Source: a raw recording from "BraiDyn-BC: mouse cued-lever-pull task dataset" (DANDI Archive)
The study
25 water-restricted, head-fixed mice were trained over 15 sessions to pull a lever with the right forelimb within 1 s of a tone and hold it for water, while the whole dorsal cortex was imaged. The collection was made to relate cortex-wide activity to movement and to behavioural change during learning.

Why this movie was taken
It is one routine excerpt of many, not chosen for its content. Awake male VGluT1-Cre::Ai162 mouse VG1-GC#48, training day 4. GCaMP6s in excitatory neurons reports population calcium, not single cells, through the intact skull. Olfactory bulbs top, visual cortex bottom, left hemisphere left. Left panel: blue-excited fluorescence, fixed contrast. Right panel: blue minus violet dF/F against each pixel's 25th percentile in this clip, -4.4% (black) to +33.5% (white); some blood-flow signal remains on vessels. 199 frames, 0-59.4 s, about 0.3 s apart, each averaging 9 raw frames, so faster changes are blurred. No spatial scale. Tones (0.2 s): 3.9, 9.9, 19.6, 25.7, 48.9 s (rewarded pulls), 58.5 s (pull too short). Water: 4.4, 10.5, 20.3, 26.3, 49.5 s. Other pulls start at 15.2, 28.3, 30.4, 34.3, 38.0, 41.3, 44.6, 54.3 s; licking accompanies most pulls.

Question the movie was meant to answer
Does cortical activity change around tones, pulls, licking and water, and if so where and when?

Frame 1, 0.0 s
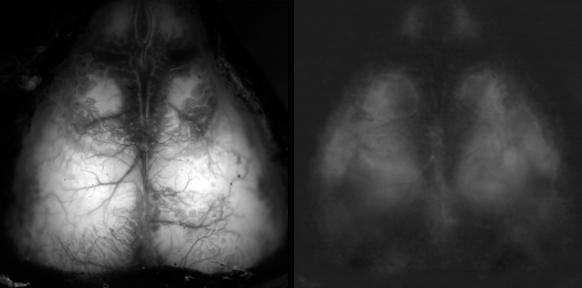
The dorsal cortex of this awake mouse is a sheet of linked areas: frontal and motor cortex toward the nose, somatosensory cortex behind and lateral to it, retrosplenial cortex along the midline and visual cortex at the back. Excitatory neurons here exchange signals locally, across the callosum and with thalamus. When they fire, calcium enters and GCaMP6s brightens, rising within a few hundred milliseconds and decaying more slowly, so each pixel sums cell bodies and neuropil from many neurons. The experiment asks how a tone, forelimb pull, licking and water engage these areas on training day 4, when the tone-pull association is probably still forming.

Nearly four seconds before the first tone, the cortex is already unevenly active. Frontal-motor and somatosensory cortex sit moderately above their low reference in both hemispheres, roughly symmetrically, while posterior visual cortex and the strips flanking the midline stay near it; the olfactory bulbs are slightly raised. No pull is listed yet, so this may be spontaneous activity, whisking or posture, or calcium lingering from movement before the clip. The raw fluorescence is brightest over parietal cortex, but that mostly reflects indicator expression, bone and vessels, not firing. The faint midline signal follows vessels and may be residual blood flow.

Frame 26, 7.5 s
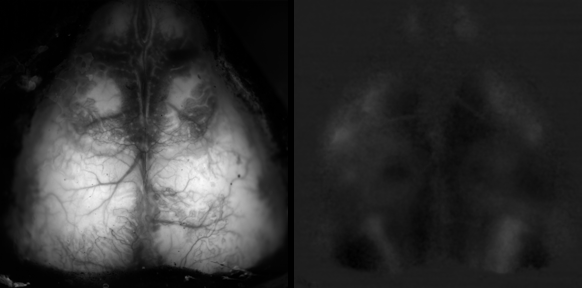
The first rewarded trial switches frontal-motor and somatosensory cortex on together, with posterior areas following later. Before it, the cortex is not simply quiet. The opening activity spreads to visual cortex by 0.6 s and fades by 1.2 s; visual cortex rises again at 1.5 s, and then retrosplenial neurons flanking the midline peak near 2.1 s while anterior-lateral cortex lies below reference, an alternation that occurs without a listed tone or pull. A lull follows. By 4.2 s, just after tone and pull onset, frontal-motor and somatosensory cortex are both raised on both sides, and visual cortex stays low through 5.1 s. By 6.3 s frontal signal has fallen, but somatosensory activity persists and visual cortex and, more clearly, the olfactory bulbs have risen.

The bilateral pattern argues against right-forelimb drive alone, which should favour left motor cortex; in another task, movement was also preceded by widespread bilateral activity (PMC8324299). Licking, orofacial feedback and arousal probably contribute, and the late bulb rise might reflect sniffing. Tone, pull and water fall too close together to separate here.

At 7.5 s most areas are near or below reference, leaving weak activity in lateral frontal-orofacial cortex and paired bands in medial visual cortex. The bands are probably local visual or spontaneous activity.

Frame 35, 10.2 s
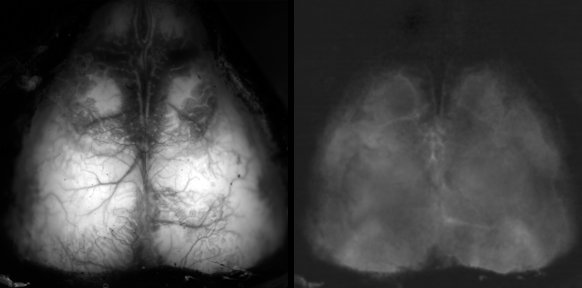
The cortex moves from a quiet, patchy state into broad bilateral activation, and the shift starts before the second tone. The paired medial visual bands strengthen briefly at 7.8 s, then the right one fades by 8.4 s while the left lingers, as expected of local spontaneous or visual activity rather than a task response. By 8.7–9.0 s excitatory populations flanking the midline, mainly retrosplenial cortex, are rising together, and by 9.6 s visual and lateral somatosensory cortex have joined. With the tone at 9.9 s, this early phase cannot be tone-evoked. It probably reflects a change in arousal, posture or movement preparation; anticipation is possible but untested here.

At 10.2 s, after the tone and just before water, nearly all dorsal cortex is raised. Frontal-motor areas are nearly symmetrical, but left forelimb somatosensory cortex is somewhat ahead of the right (about 11% against 8%), which would fit feedback from the pulling limb. Tone, pull and arousal may all add to the earlier rise. Vessels now stand out sharply, so a blood-volume change or vertical brain movement probably contributes along them. The olfactory bulbs, unlike cortex, dip at 9.0–9.6 s and then nearly recover.

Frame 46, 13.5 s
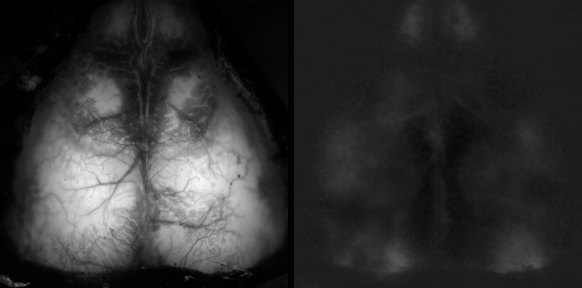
The second rewarded trial runs a similar course to the first: broad bilateral excitation peaks around the 10.8 s frame, just after water, then withdraws from the front while more posterior areas stay active. Somatosensory cortex begins clearly stronger on the left, about 16% against 11% in the forelimb region at 10.5 s, and becomes symmetrical there by 11.1 s. A brief left excess as the lever is pulled fits right-limb drive or feedback, on top of a bilateral component that licking, posture and arousal probably supply. By 11.4 s frontal-motor signal is falling, but medial somatosensory cortex, probably hindlimb and trunk territory, remains raised on both sides until 12.9 s. This regional difference is hard to explain by slow GCaMP6s decay alone, so continued body movement or its sensory feedback is likely.

Visual cortex keeps its own timing, with the right side strongest at 11.4–12.0 s and the left patch clearer by 12.3 s. The olfactory bulbs rise late, staying bright through 12.9 s, perhaps through sniffing. The midline vessel signal has largely gone by 11.4 s, consistent with a brief movement-linked blood-volume change.

By 13.5 s retrosplenial cortex has dropped below reference, leaving weak visual, lateral somatosensory and bulb activity. Two similar trials suggest a repeatable sequence but cannot separate its causes.

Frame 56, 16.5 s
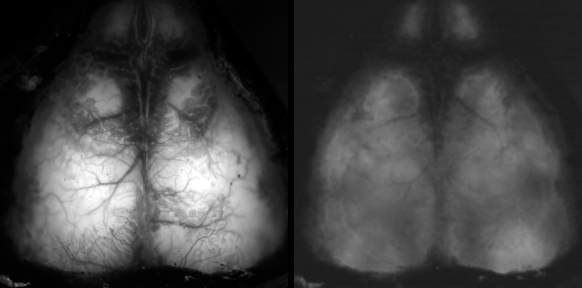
An unrewarded pull outside any listed tone now recruits nearly the same bilateral, front-to-back sequence, so neither tone nor water is needed for it. Excitatory activity first drains away: the right visual patch outlasts most other areas at 14.1 s, and by 14.4 s paired medial somatosensory regions and the olfactory bulbs sit below reference. A faint medial frontal-motor rise appears at 14.7 s and is clear on both sides by 15.0 s while posterior cortex stays low. This could be movement preparation, since the first of these frames should end before the pull at 15.2 s, though the second may include it.

By 15.6–15.9 s frontal-motor and somatosensory cortex are strongly active. The left side now leads clearly, with medial somatosensory cortex near 14% against 8% on the right, while the most medial frontal areas stay nearly equal; right-limb drive or feedback is a likely contributor. Visual cortex lags, joining by 16.5 s, strongest on the right, as the bulbs recover and somatosensory asymmetry closes. Licking, body movement and arousal probably help spread the activity, but remain unseparated. The brief midline flare traces the sinus and a branching vein, so it is probably vascular or due to brain movement rather than firing.

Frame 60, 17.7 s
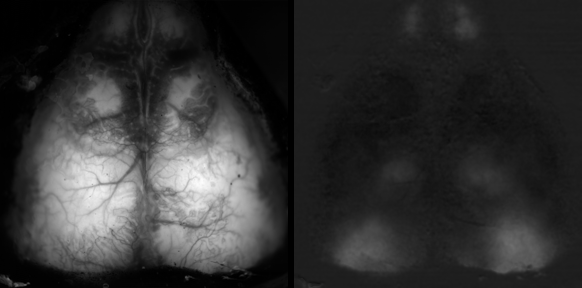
Excitatory activity withdraws from front to back after the unrewarded pull, repeating the ending of both rewarded trials. Most of the dorsal cortex is still raised at 16.8 s, but frontal-motor cortex falls sharply by 17.1 s and is below reference by 17.7 s. Since no water came, drinking a reward is not needed for this late posterior phase.

Visual cortex becomes strongly active on both sides: the left catches up by 17.1 s, and both sides stay bright as the rest fades. Indicator decay alone cannot explain the left side's late rise, so these neurons probably keep firing, perhaps through arousal, visual input from the animal's own movement, or spontaneous activity. Paired medial somatosensory patches, probably hindlimb-trunk territory, also outlast their surroundings, which fits continuing posture or body feedback.

The olfactory bulbs peak around 16.8 s and then fade, more on the left. The frontal dip suggests reduced firing, though residual blood-flow signal could deepen it.

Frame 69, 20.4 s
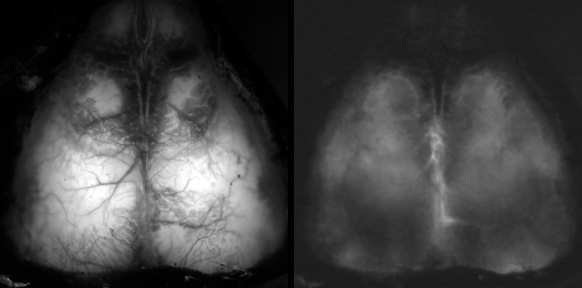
The cortex passes through a deep lull before the third rewarded trial, then excitation restarts in frontal-motor cortex. Visual cortex, especially the right, still strengthens at 18.0 s, then falls quickly. The paired medial somatosensory patches weaken and partly return by 18.6 s, so their activity is fluctuating rather than simply decaying. By 19.2 s most of the cortex is at or below reference, lowest in lateral somatosensory and parietal areas, as expected when widespread firing subsides, though blood flow may deepen the dip.

A faint medial frontal-motor rise at 19.5 s may precede the 19.6 s tone or share its averaging window. By 19.8 s both frontal-motor and retrosplenial areas are clearly active while lateral parietal cortex stays low. Unlike trial two, there is no broad rise well before the tone, so early activation is not a fixed anticipatory step. By 20.4 s, around water, somatosensory cortex has joined bilaterally, probably through pull, licking and body feedback; the bulbs stay low. The brilliant midline signal follows the sinus, so it is probably vascular or motion-related.

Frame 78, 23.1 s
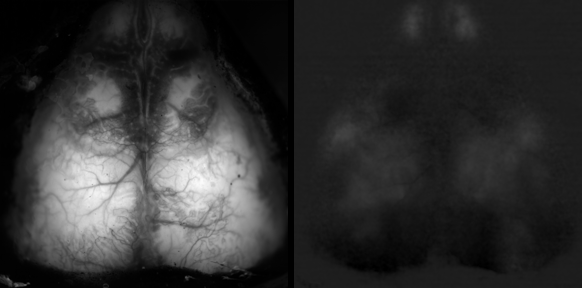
The third rewarded trial keeps somatosensory cortex engaged for about two seconds after water, then activity subsides without the strong visual phase seen after the unrewarded pull. By 21.0 s excitatory populations in medial somatosensory cortex and in lateral, probably orofacial, areas have strengthened on both sides, with frontal-motor cortex still raised. Drinking and licking feedback, with posture, probably sustain them. The medial region is somewhat stronger on the left through 21.6 s, compatible with right-limb feedback but too modest to show it.

Frontal-motor cortex falls first, by 22.2 s, while somatosensory cortex persists, so the early frontal withdrawal repeats. Visual cortex gains only a modest, mainly right-sided rise at 21.6–22.2 s, then much of it drops below reference by 22.8 s, so a strong late visual phase is not a fixed part of the sequence. The olfactory bulbs rise from 21.0 s, peak around 22.2 s and outlast most cortex, again perhaps through sniffing. At 23.1 s only weak somatosensory activity remains, clearest in the lateral patches.

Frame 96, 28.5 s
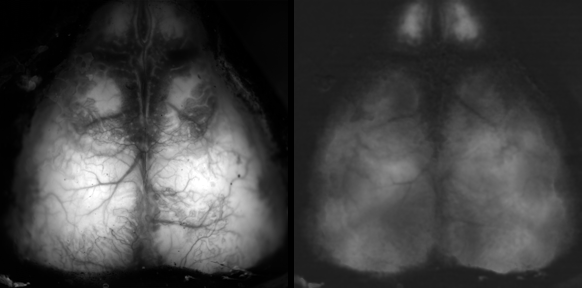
Visual cortex fires a brief bilateral burst, stronger on the right, at 24.0 s, and retrosplenial cortex joins it to 24.3 s, while frontal-motor and most somatosensory areas stay nearly quiet; it is largely gone by 24.9 s. With no listed tone, pull or water nearby and very little recorded body movement, it is probably spontaneous activity or a response to something seen. It also weakens the idea that strong visual activity is just the tail of a pull.

The fourth rewarded trial then starts from a low state, with posterior cortex at its floor by 25.5 s. Near the 25.7 s tone, retrosplenial and frontal-motor cortex are faintly raised while lateral parietal cortex is depressed, a weaker version of trial three's onset. By 26.7 s, after water, frontal-motor and somatosensory cortex are strongly active on both sides; the bright midline is again probably vascular or motion-related.

Medial somatosensory cortex stays high at 27.6 s, probably from licking and body feedback, as the bulbs rise. By 28.5 s frontal signal has eased while visual cortex has joined. The pull at 28.3 s overlaps this spread, so a late trial phase and a new movement cannot be separated.

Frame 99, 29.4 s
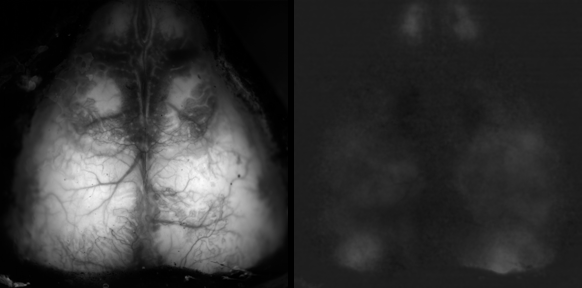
Excitatory activity collapses across most of the dorsal cortex within about half a second, and the pull at 28.3 s does not start a new strong frontal wave. Activity stays broad through 28.8 s, but by 29.1 s the little frontal-motor signal that remained has dropped, and by 29.4 s its medial part is at or below reference. After the unrewarded pull at 15.2 s, frontal-motor cortex was strongly active at a comparable delay, so a lever deflection alone does not set the size of the response. The recordings make the difference plain: the 15.2 s pull lasted about a second with licking throughout, whereas this one was momentary with no lick contact. The spread at 28.5 s is therefore mainly the late phase of trial four, and sustained pulling or licking, rather than brief lever movement, is the more likely partner of the frontal wave.

Visual cortex again outlasts the rest, narrowing to a posterior patch in each hemisphere, while somatosensory cortex keeps only faint activity. These visual neurons probably keep firing as other areas fall quiet. The olfactory bulbs fade too. So steep a fall suggests that firing stopped broadly, though a delayed rise in blood volume could exaggerate it.

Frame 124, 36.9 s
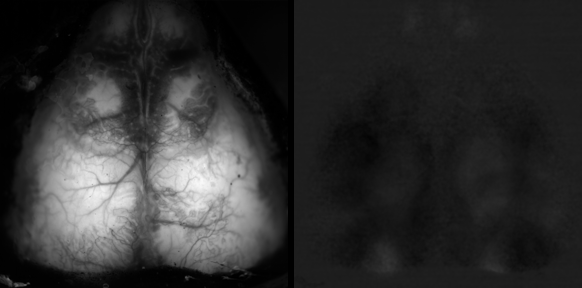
Two unrewarded pulls outside any listed tone, at 30.4 and 34.3 s, each drive a full bilateral cycle of excitation, which strengthens the case that movement and its accompanying licking, posture and arousal can launch this pattern without cue or water. By 30.6 and 34.5 s, frontal-motor and somatosensory cortex are raised while visual cortex lags. Just over a second after each pull, the olfactory bulbs are bright and visual cortex has joined modestly. Somatosensory cortex is stronger after the first pull; after the second, frontal activity has faded by 35.7 s and a right lateral posterior area stands out, so the late phase varies.

The second cycle has a visible prelude. At 33.9 s retrosplenial cortex and a medial strip running toward frontal cortex rise on both sides while left lateral and visual cortex are low, which may be preparation or a spontaneous event that the pull followed.

The midline vessels brighten within about 0.2 s of both pulls and fade within a second. That is probably too fast for blood flow driven by the new activity; as there is almost no sideways image shift, a movement-linked change in sinus blood volume or vertical brain movement is likelier.

The lulls differ too: right visual cortex is lowest at 33.0 s, whereas lateral somatosensory cortex, more on the left, is lowest at 36.9 s, when small medial visual patches persist. Reduced firing and delayed blood-volume changes may both contribute.

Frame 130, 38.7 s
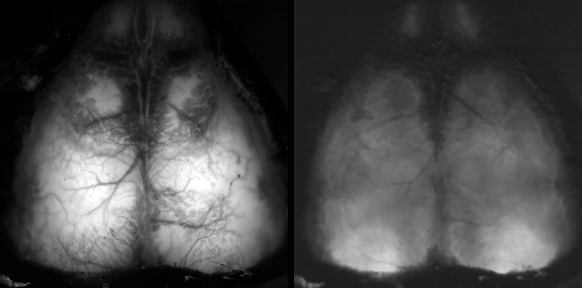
The pull at 38.0 s, again without tone or water, launches another bilateral cycle, but visual cortex joins unusually early and strongly. Beforehand, excitatory populations stay fairly quiet: right lateral visual cortex is lowest at 37.5 s, a small left medial visual patch persists, and the olfactory bulbs dip. A faint rise in retrosplenial and other medial cortex at 37.5–37.8 s may reflect preparation, since the first of these frames should end before the pull.

Frontal-motor and somatosensory cortex are raised by 38.1 s, and somatosensory cortex strengthens by 38.4 s without a clear left bias, while most of visual cortex still lags. Between 38.4 and 38.7 s, visual cortex surges on both sides from a few percent to above 20%, becoming the strongest region, and the bulbs brighten. After the 15.2 s pull it joined about 1.3 s later. So steep a rise suggests near-synchronous firing, probably from arousal, self-generated visual input or a coincident spontaneous burst. This pull was short and the recorded body movement ordinary, so unusually vigorous movement is a poor explanation.

The midline turns from relatively bright to relatively dark by 38.7 s mainly because cortex beside it brightens, so this contrast says little about brain movement.

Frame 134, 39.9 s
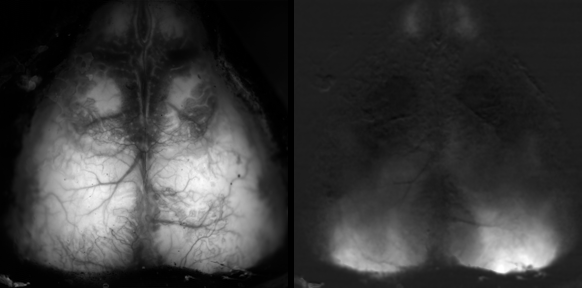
Visual cortex continues its surge after the 38.0 s pull while the rest of the dorsal cortex shuts down from front to back. Excitatory populations in both visual areas climb to the display ceiling by 39.0 s, so their true peak is hidden, and they stay near it at 39.3 s. Meanwhile frontal-motor cortex holds through 39.0 s, dims by 39.3 s and falls below reference by 39.9 s. Because visual signal rises before this withdrawal, the late phase here is renewed firing, not just leftover calcium. Its later persistence, however, could partly be slow GCaMP6s decay from a high peak.

By 39.9 s the right visual area is stronger and broader than the left, ending sharply against quiet retrosplenial cortex, as expected if firing respects an areal border. Arousal, self-generated visual input or a spontaneous burst remain possible. The olfactory bulbs brighten with visual cortex at 39.0–39.3 s and then fade, perhaps reflecting shared arousal or sniffing.

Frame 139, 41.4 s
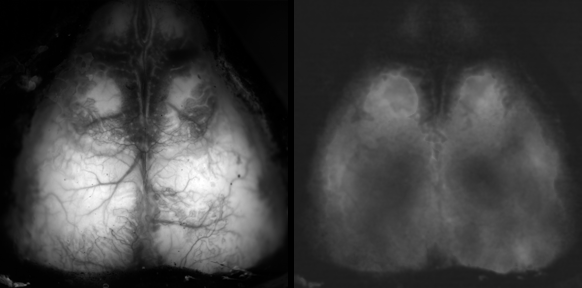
Visual firing subsides, and a new cycle of excitation begins before the pull at 41.3 s. Both visual areas dim steadily from 39.9 s and are nearly at reference by 40.8 s, as expected if firing has stopped and GCaMP6s calcium signal is decaying. The olfactory bulbs fade as well.

At 40.8 s, small paired medial frontal-motor patches and a left lateral, probably whisker or orofacial, somatosensory patch are faintly raised, by only a percent or two. By 41.1 s frontal-motor, retrosplenial and lateral somatosensory cortex are clearly active on both sides. This frame may include the pull's first moments, but medial frontal-motor cortex has already reached about 9%, whereas frames that just caught earlier pull onsets showed only about 1–5%. Frontal firing therefore very probably led the registered pull, whether as preparation, licking, whisking, arousal or limb movement too small to move the lever; in other mice, upcoming self-initiated lever pulls can be decoded from widespread cortical activity beforehand (PMC9671502). Paired parietal-medial somatosensory areas instead stay low, deepest on the right, resembling the onsets of trials three and four.

By 41.4 s activity has spread to most of the cortex, partly filling those areas, without a clear left motor bias.

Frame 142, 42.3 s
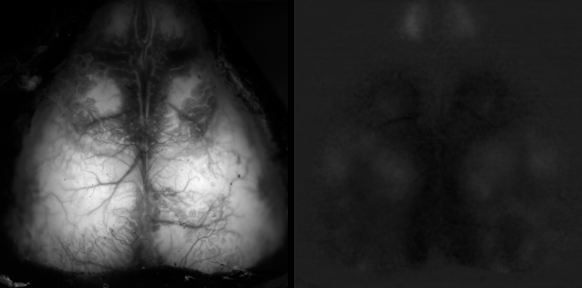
The pull at 41.3 s, again without tone or water, produces a short cycle: excitation stays broad at 41.7 s, then collapses to near or below reference by 42.3 s. The lever was held only about 0.2 s with brief licking, so the short response fits a short movement. Paired parietal-medial somatosensory areas, lowest at 41.4 s, come level with their surroundings by 41.7 s, partly because those are falling, and faint medial and lateral somatosensory patches are among the last cortical signal at 42.3 s. Late in and late out suggests that the medial areas follow body or posture feedback rather than launch the movement.

Frontal-motor cortex falls sharply by 42.0 s, as in earlier cycles. Visual cortex gains only a modest, mainly right-sided rise and fades with the rest, unlike its surge after the 38.0 s pull. Similar pulls can therefore end very differently in visual cortex; weaker arousal or depression left by that surge might contribute.

The olfactory bulbs reach a small peak as cortex falls, more on the left. They have trailed cortex by under a second or so in earlier cycles too, so this is what a delayed follower would do and does not by itself show a separate drive; sniffing that accompanies movement remains a good guess. Midline and frontal vessels darken by 41.7 s, so brain movement or blood flow probably contaminates the signal there.

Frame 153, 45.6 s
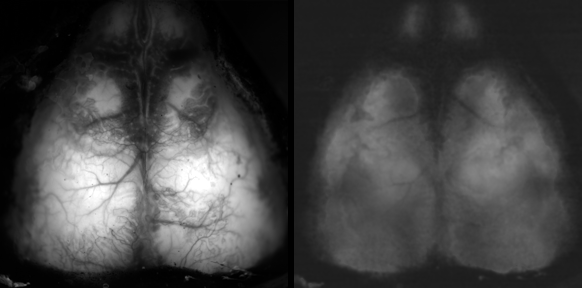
Between pulls, the cortex splits into a medial active system and a quieter lateral one, as it did near 2.1 s. Excitatory neurons in retrosplenial cortex, and in a medial strip running forward from it, rise on both sides to a peak of about 7% near 43.8 s. Visual cortex, lowest at 43.5 s, and then lateral somatosensory cortex fall below reference. The vessels stay dark within the active strip, so this is probably neural signal, perhaps an internally driven state of quiet rest, which the very low recorded body movement supports. The somatosensory dip is less certain: it is only about 1% before blood-flow correction and about 3% after, so much of it may be correction for changing blood volume rather than lost firing.

The strip has nearly faded by 44.4 s with no frontal rise, so it does not lead smoothly into the 44.6 s pull, and visible activity before movement is not a fixed step. By 45.0 s frontal-motor and lateral, probably orofacial, cortex are active on both sides, with another midline vessel flare. By 45.6 s medial somatosensory cortex has strengthened, more on the right, which argues against right-limb feedback dominating. Visual cortex joins moderately as the olfactory bulbs brighten.

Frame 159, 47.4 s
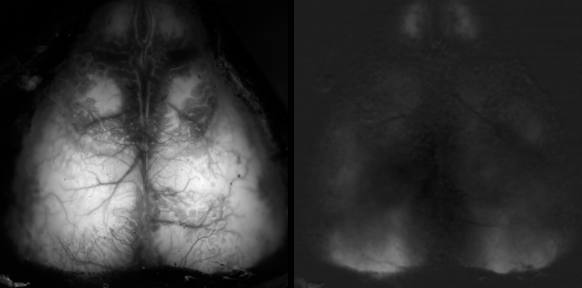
The 44.6 s pull, like those at 15.2 and 38.0 s, ends in strong visual firing as the rest of the dorsal cortex shuts down. Excitation is broadest at 45.9 s, then frontal-motor cortex dims and is near reference by 46.5 s. Meanwhile both visual areas strengthen and hold at roughly 14–17% to 47.1 s, so their neurons are firing anew rather than just holding leftover calcium.

The active visual population also shifts: on the left, signal concentrates at the posterolateral edge at 46.8 s and then moves medially, while the right medial part peaks at 47.1 s. By 47.4 s all visual signal has roughly halved, leaving the left medial part strongest. Such redistribution suggests activity spreading locally, whether from self-generated visual input or internally.

Medial somatosensory cortex persists on the right until 47.1 s, well after the left, perhaps reflecting left-sided body or posture feedback. By 47.4 s retrosplenial cortex and adjoining left parietal cortex have slipped slightly below reference while visual cortex is still raised, the reverse of 43.8 s. This is not a fixed opposition, since the two areas rose together at 9.3–9.6 and 24.0 s. The olfactory bulbs stay bright through 47.1 s, then fade.

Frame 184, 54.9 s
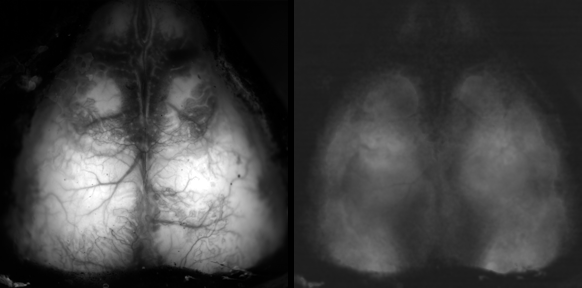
The fifth rewarded trial runs a full cycle from a deep lull, a brief burst follows with no pull at all, and the unrewarded 54.3 s pull then starts another cycle in which visual cortex is engaged early. At 48.6 s, just before the tone, most excitatory populations are below reference, lowest in paired parietal-medial somatosensory areas and right visual cortex, so no anticipatory rise is visible. By 49.8 s, just after water, frontal-motor and lateral, probably orofacial, cortex lead on both sides, fitting licking. By 51.0 s medial somatosensory cortex is high and the bulbs brighten, and by 51.3 s visual cortex has joined on both sides; by 52.5 s nearly all have fallen.

At 52.8 s frontal-motor, retrosplenial and lateral somatosensory cortex jump together to about 4–7%, sparing visual cortex, and subside by 53.4 s. The pattern matches the onset of a pull cycle at 41.1 s, yet no lever or lick contact is recorded, so it may be a twitch, a withheld movement or a spontaneous event that did not grow. The midline vessel signal that comes with it suggests some unlisted movement.

Left visual cortex swings from low at 52.5 s to active at 53.7–54.0 s, before the pull, while somatosensory cortex stays low. This is probably spontaneous or visually driven firing. At 54.9 s visual cortex is strong on both sides alongside somatosensory and frontal-motor areas, while the bulbs lag, so its early entry may partly reflect that prior activity.

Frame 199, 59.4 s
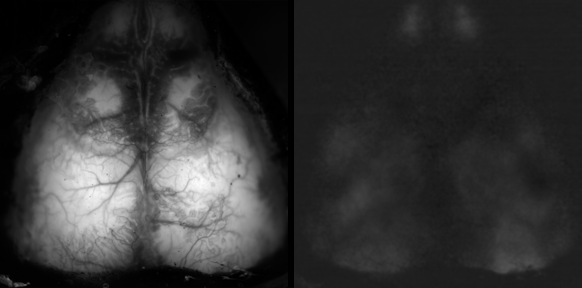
The cortex runs a full bilateral cycle with no listed pull, and the last tone arrives while excitation is still raised. After the 54.3 s pull, frontal-motor cortex is at or below reference by 55.8 s, while paired medial somatosensory patches persist and the olfactory bulbs brighten, repeating the usual ending. From a low state at 56.4 s, with the medial somatosensory patches still faintly active, left visual cortex rises first at 56.7 s, and frontal-motor, somatosensory and retrosplenial populations follow by 57.0 s. By 57.9 s nearly all dorsal cortex and the bulbs are bright, before the 58.5 s tone. A single lick contact is recorded at 57.1 s, so licking, with arousal or body movement, probably accompanies this, and a lever pull is not required. Forelimb somatosensory cortex is stronger on the left, about 17% against 12% at 57.6 s, so a left excess is not by itself a mark of pulling with the right limb.

At 58.8 s visual cortex stays strong and somatosensory cortex only moderately raised, and by 59.4 s most areas are near reference. The tone and short pull, with no lick contact, produce no clear new frontal wave, perhaps because the pull was brief or the cortex was already engaged. Across the clip, frontal and somatosensory activity follows movement and state more consistently than tone or water.

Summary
Excitatory neurons across the dorsal cortex alternate between quiet and broad activation, linked by cortical, callosal and thalamic connections, and GCaMP6s reports their summed calcium. In most cycles, frontal-motor and somatosensory cortex activate nearly together in both hemispheres, then frontal cortex shuts down, usually 0.3–1 s before medial somatosensory cortex; visual cortex and the olfactory bulbs often peak later.

This pattern accompanied rewarded trials (5.1, 10.2–10.8, 20.4, 26.7, 49.8 s) and unrewarded pulls (15.6, 30.6, 34.5, 38.4, 41.4, 45.0 s). It was not rigid. The momentary, lick-free pulls at 28.3 and 58.7 s started no clear new wave, a full cycle at 57.0–57.9 s had a lick but no pull, and a brief frontal-retrosplenial burst at 52.8 s had neither. Visual activity was strong at 10.5–11.1, 17.1, 39.0–39.3, 46.5–47.1 and 58.2 s, weaker and mainly right-sided after the 41.3 s pull, and also burst without any pull at 24.0 s. Most cortex returned near reference by 59.4 s. Arousal, licking, posture and sensory feedback probably shape these differences. Blood volume and brain movement contaminate the signal, especially along midline vessels, and the blood-flow correction deepens some of the somatosensory lows between pulls.

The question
Partly. Cortical activity clearly changes around most pulls: bilateral frontal-motor and somatosensory excitation is visible within about 0.5 s, and visual cortex commonly joins within about 1.5 s. Frames at 15.6–17.7 and 38.1–39.9 s show this without tone or water, so neither is required. Over the clip, frontal signal tracks recorded body movement closely (correlation 0.93 across 2 s averages), whereas visual signal does so weakly (0.26). Activity sometimes rose beforehand (9.0–9.6, 33.9, 40.8–41.1 s), but not always (48.6 s).

No distinct tone or water response can be isolated, because tone, pull, licking and water nearly coincide. In two other clips of this mouse, 17 tones that drew no pull gave no consistent frontal change, which argues against a large tone response. Nearly every strong pull response here came with licking, so the two cannot be separated. Left somatosensory cortex was stronger in some pulls (10.5, 15.6–15.9, 21.0 s), but also in the cycle without a pull, so no reliable right-forelimb signature emerges. One day-4 clip cannot show learning.

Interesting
1. Visual cortex fires strongly after some pulls (17.1, 39.0, 47.1 s) but less after another (41.3 s), and also without one (24.0 s). Since it hardly tracks body movement, arousal, self-generated visual input or spontaneous bursts could set its gain. The variability is clear; the cause is uncertain. Pupil and face video, compared in light and darkness, could test this.

2. Retrosplenial cortex and a medial strip became active while lateral areas were low at 2.1, 33.9 and 43.8 s, usually with little body movement. This may be an internally driven resting state. It is not a strict switch with visual cortex, because the two usually rise together (correlation 0.53). I am fairly sure of the pattern but not of its meaning. Check recurrence across sessions with full hemodynamic correction, then record spikes in both areas.

3. The olfactory bulbs brighten late, following frontal and somatosensory cortex by about 0.6–0.9 s throughout. Sniffing or arousal tied to movement may drive them; in awake mice, odour-evoked bulb output is well predicted by sniff timing (PMC3610170). The delay recurs, but the cause is a guess. Record breathing, and block one nostril to see whether that bulb loses its rise.

